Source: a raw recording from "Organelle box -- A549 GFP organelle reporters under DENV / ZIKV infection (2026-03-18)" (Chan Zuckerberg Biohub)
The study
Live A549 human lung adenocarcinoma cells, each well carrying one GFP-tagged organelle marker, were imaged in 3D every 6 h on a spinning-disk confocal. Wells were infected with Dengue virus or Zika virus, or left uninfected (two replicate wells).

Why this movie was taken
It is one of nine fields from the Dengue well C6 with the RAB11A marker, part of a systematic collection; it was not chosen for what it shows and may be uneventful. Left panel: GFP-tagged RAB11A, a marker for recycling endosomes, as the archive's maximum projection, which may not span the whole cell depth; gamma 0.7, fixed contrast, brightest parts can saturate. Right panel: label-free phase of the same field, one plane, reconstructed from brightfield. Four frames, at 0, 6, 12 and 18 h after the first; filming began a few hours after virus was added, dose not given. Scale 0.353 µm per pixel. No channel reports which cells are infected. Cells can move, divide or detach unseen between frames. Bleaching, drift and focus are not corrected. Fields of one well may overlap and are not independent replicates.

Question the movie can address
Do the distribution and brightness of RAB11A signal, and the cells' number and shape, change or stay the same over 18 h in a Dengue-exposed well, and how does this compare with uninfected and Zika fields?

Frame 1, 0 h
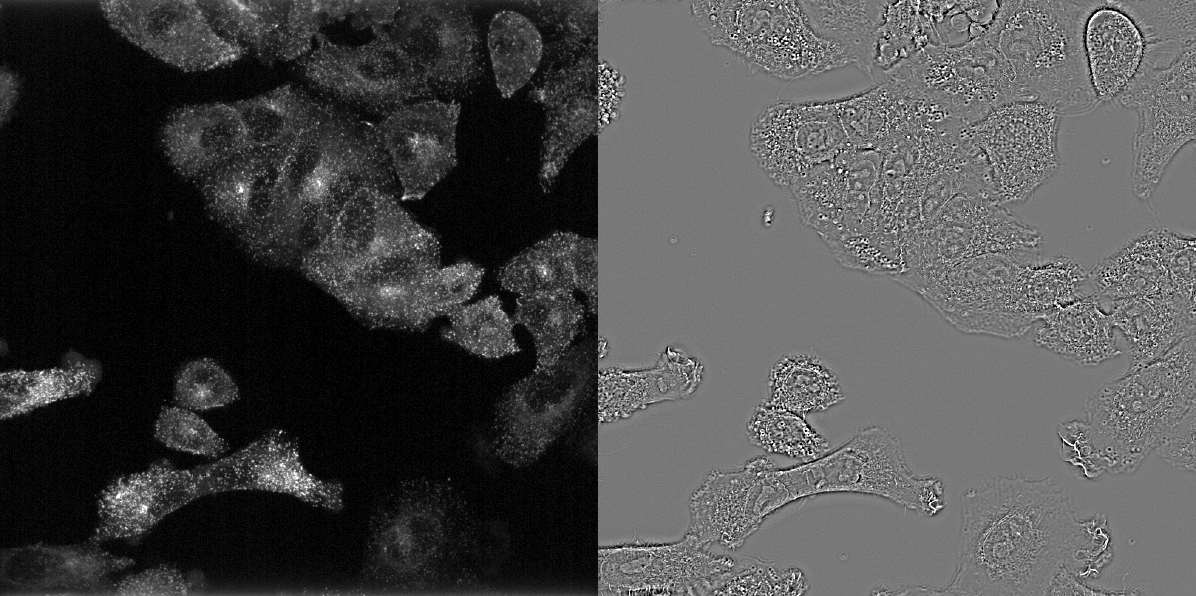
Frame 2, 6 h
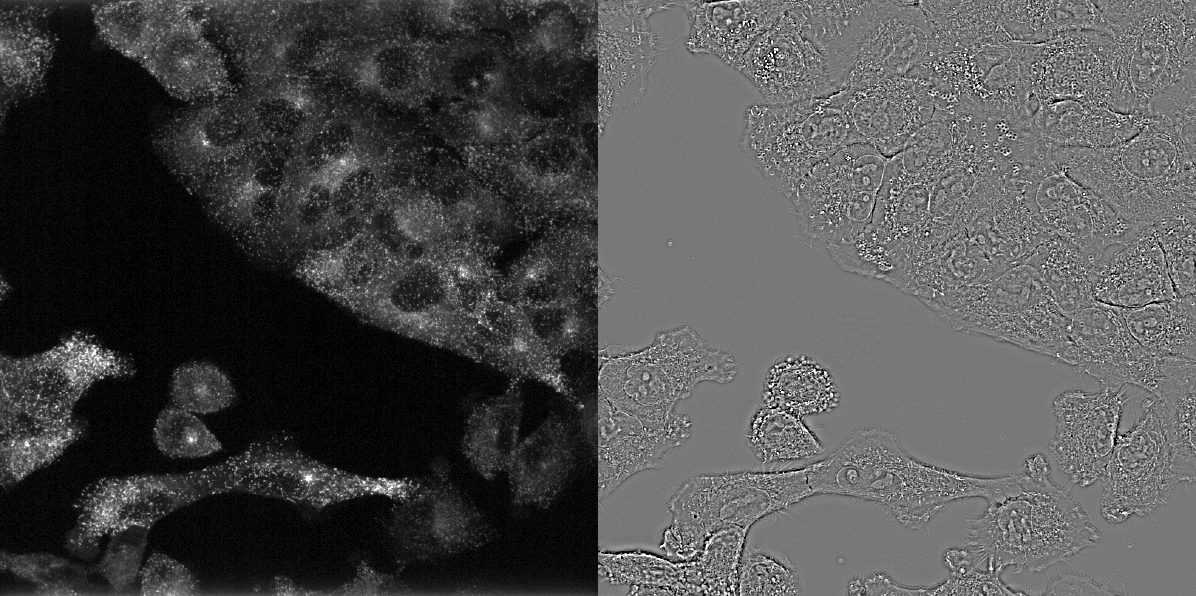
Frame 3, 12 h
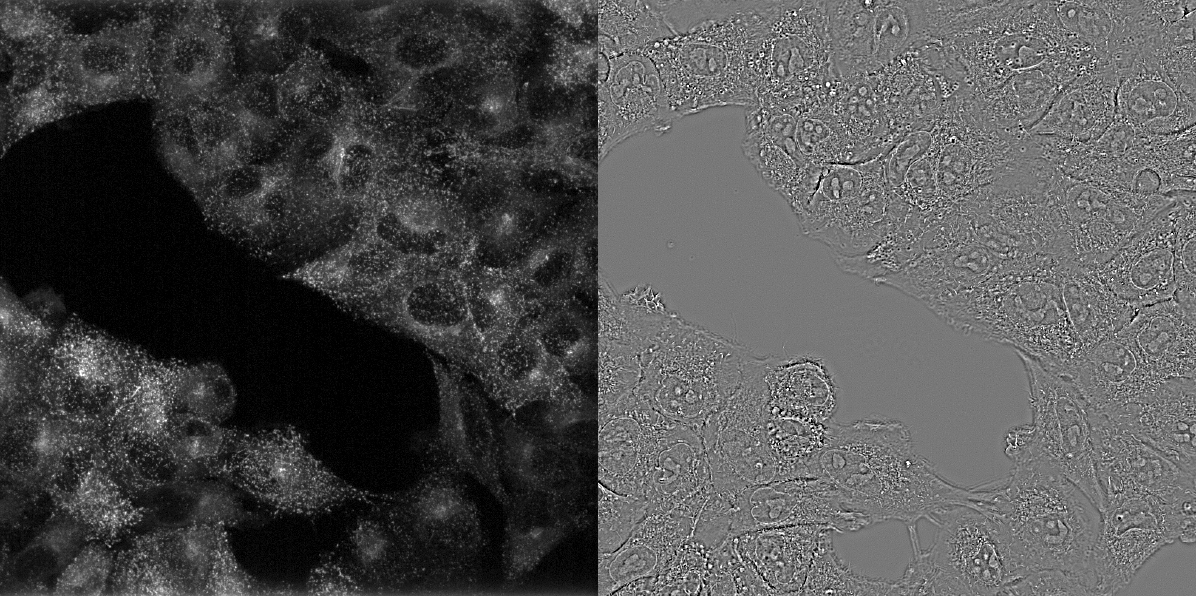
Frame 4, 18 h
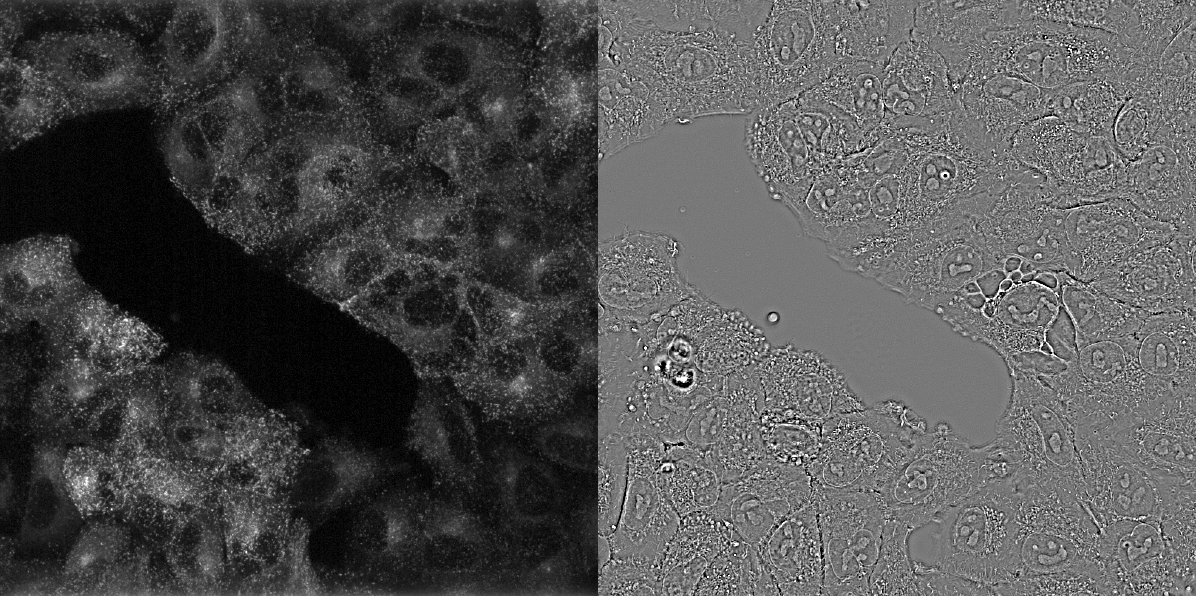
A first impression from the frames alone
Large compartments appear around one nucleus within 6 h, with RAB11A low inside them. Frames: at 18 h, sharply outlined angular and rounded compartments surround one nucleus in phase. No such outlines are visible there at 12 h, and RAB11A is low inside them. Inference: these are large vacuoles made by macropinocytic, endosomal or ER swelling, or fluid-filled spaces between or beneath cells. The partly angular, mesh-like outline leaves the second reading open. The notes report similar compartments at 18 h in both Zika fields and not clearly in two uninfected fields, but this is one cell in one Dengue field and nothing reports infection. If these are vacuoles, the lack of strong RAB11A on their boundaries would argue against swollen recycling endosomes.

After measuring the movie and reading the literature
Clear compartments appear around one cell's nucleus
In one of two dengue-exposed fields viewed, a single lung-cancer cell came to show several large, clear, sharply walled compartments around its nucleus within six hours, and a recycling-endosome marker was low in four of the five outlined there as new; nothing shows that this cell was infected or that virus caused the change.

The tests that would settle this, a z-stack, membrane or fluid dyes and viral antigen, are not available. What follows is a description of one cell, in one of two Dengue fields viewed.

At 12 h its nucleus lies in ordinary granular cytoplasm. At 18 h the same nucleus, matched by eye, is partly ringed by about ten smooth compartments with sharp bright walls. Very bright phase pixels in a fixed window over the cell go from 0.4-0.6% at the first three times to 3.05%; the whole panel goes from 0.64 to 0.96% between 12 and 18 h. The largest measures 16.5 by 8.9 µm.

RAB11A is low in four of the five compartments outlined as new: 12-14 units against 37 in nearby cytoplasm; the fifth reads 49. A sixth outlined region was already low at 12 h and is not counted. The four sites fell 56-72% from 12 h. However, the nucleus fell 42% and cytoplasm 17%, and the alignment is weak, so part of that fall is general. No clear RAB11A rim is seen, weakly against swollen recycling endosomes.

Could the imaging make this? Phase is one plane and its contrast rose between frames, even over the nucleus, so a focus change may have sharpened the walls. It would not by itself explain the matching RAB11A change. The maximum projection can hide rims and cannot tell a vacuole from fluid under or between overlapping cells. Sheet gaps read 1.2-3.7, so open holes are unlikely. I infer intracellular vacuoles at about 70%.

Across movies, unblinded, similar cells are plain at 18 h in two of two Zika fields, in none of one other Dengue field, and in none of two uninfected fields, apart from one ambiguous outlined oval in an uninfected cell at 6 h. The Zika compartments are less consistent: of six sampled, three were below their surroundings in RAB11A (12.3 against 44.4, 20.3 against 34.6, 11.0 against 16.8) and three about equal (28.7 against 28.5, 40.4 against 44.4, 16.1 against 15.6). The automatic detector failed its positive control and also fired in an uninfected field. With one well per virus and no infection marker, a virus cause is about 40%.

Zika-induced vacuolation, attributed to swollen ER, is known in other cells, Dengue exposure vacuolates monocytes, and drug-treated A549 cells vacuolate. The dataset record reports no result, and the primary Zika paper could not be opened. This is a real event of a known kind; Dengue as its cause, and the source of the membrane, remain untested.

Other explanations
1. Fluid beneath or between overlapping cells, or retraction from a neighbour, about 20%. For: angular mesh-like walls, the largest compartment lies along a cell border; overlapping cells would also give dim but non-zero GFP in a projection. At 0 h a walled space at the top of this field reads 2.5, a true gap. Against: B-E read 12-14 and the neighbour border persists. Needs a z-stack.
2. Focus or reconstruction change revealing compartments already there, about 10%. For: phase contrast rose between 12 and 18 h, also over the nucleus. Against: the RAB11A projection falls at the same sites, and neighbouring cells do not show such walls.
3. Swollen recycling endosomes, about 5% (a subset of the vacuole reading). Against: no clear RAB11A rim; weak, as stretching may dilute the marker and the projection blurs rims.
4. Rival for cause: vacuolation from stress, crowding, light or spontaneous macropinocytosis, about 60% for this cell. For: a single cell; A549 can vacuolate without virus under a drug. Against: no clear case in two uninfected fields, a small sample.

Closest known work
Nearest opened: PMC6971992 (excerpts), a review: Zika infection gives large ER-derived cytoplasmic vacuoles and paraptosis-like death, citing Monel 2017. Same: large vacuoles in flavivirus-exposed cells. Differs: Zika, no RAB11A.
PMC8121593 (excerpts): Dengue exposure vacuolates blood monocytes (82.5% against 24.1% mock at 24 h). Differs: blood phagocytes, stained smears.
PMC9267113 (excerpts): A549 cells form macropinocytic vacuoles under jaspine B. Same cell line; drug, no virus.
PMC7508361 (excerpts): Zika vacuolation in myoblasts. PMC9555206 (excerpts): Zika vacuoles in neural progenitors; says Monel used HeLa, fibroblasts and astrocytes.
Not opened: PMC5470047 (Monel 2017; tried, not in the collection). PMC4329815 and PMC5342458: titles and openings only.
Left as new: at most one live A549 cell in a Dengue-exposed well with RAB11A displaced from most compartments.

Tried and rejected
Watershed and ellipse masks in a check: leaked or misplaced (a factor-1.2 coordinate error); replaced by overlaid polygons in a check.
Long-ridge detector: did not pick out the known cell; discarded.
Closed-compartment detector: 3 hits on the main cell at 18 h and 0 earlier in that movie. It missed the clear compartments in ZIKV_5 and those in the upper ZIKV_0 cells, gave 3 hits in uninfected1_3 (0, 12, 18 h) and 4 in ZIKV_0 at 6 h. Those hits were not all inspected. It fails its positive control, so it supports no prevalence claim in either direction.
The 0 h walled space at the top edge as an earlier example: GFP near background, so a gap.
Opening a sixth other movie: limit reached.
Not run: z-stack inspection, dyes and antigen staining (data absent); blind scoring of all 36 fields (only six movies accessible).

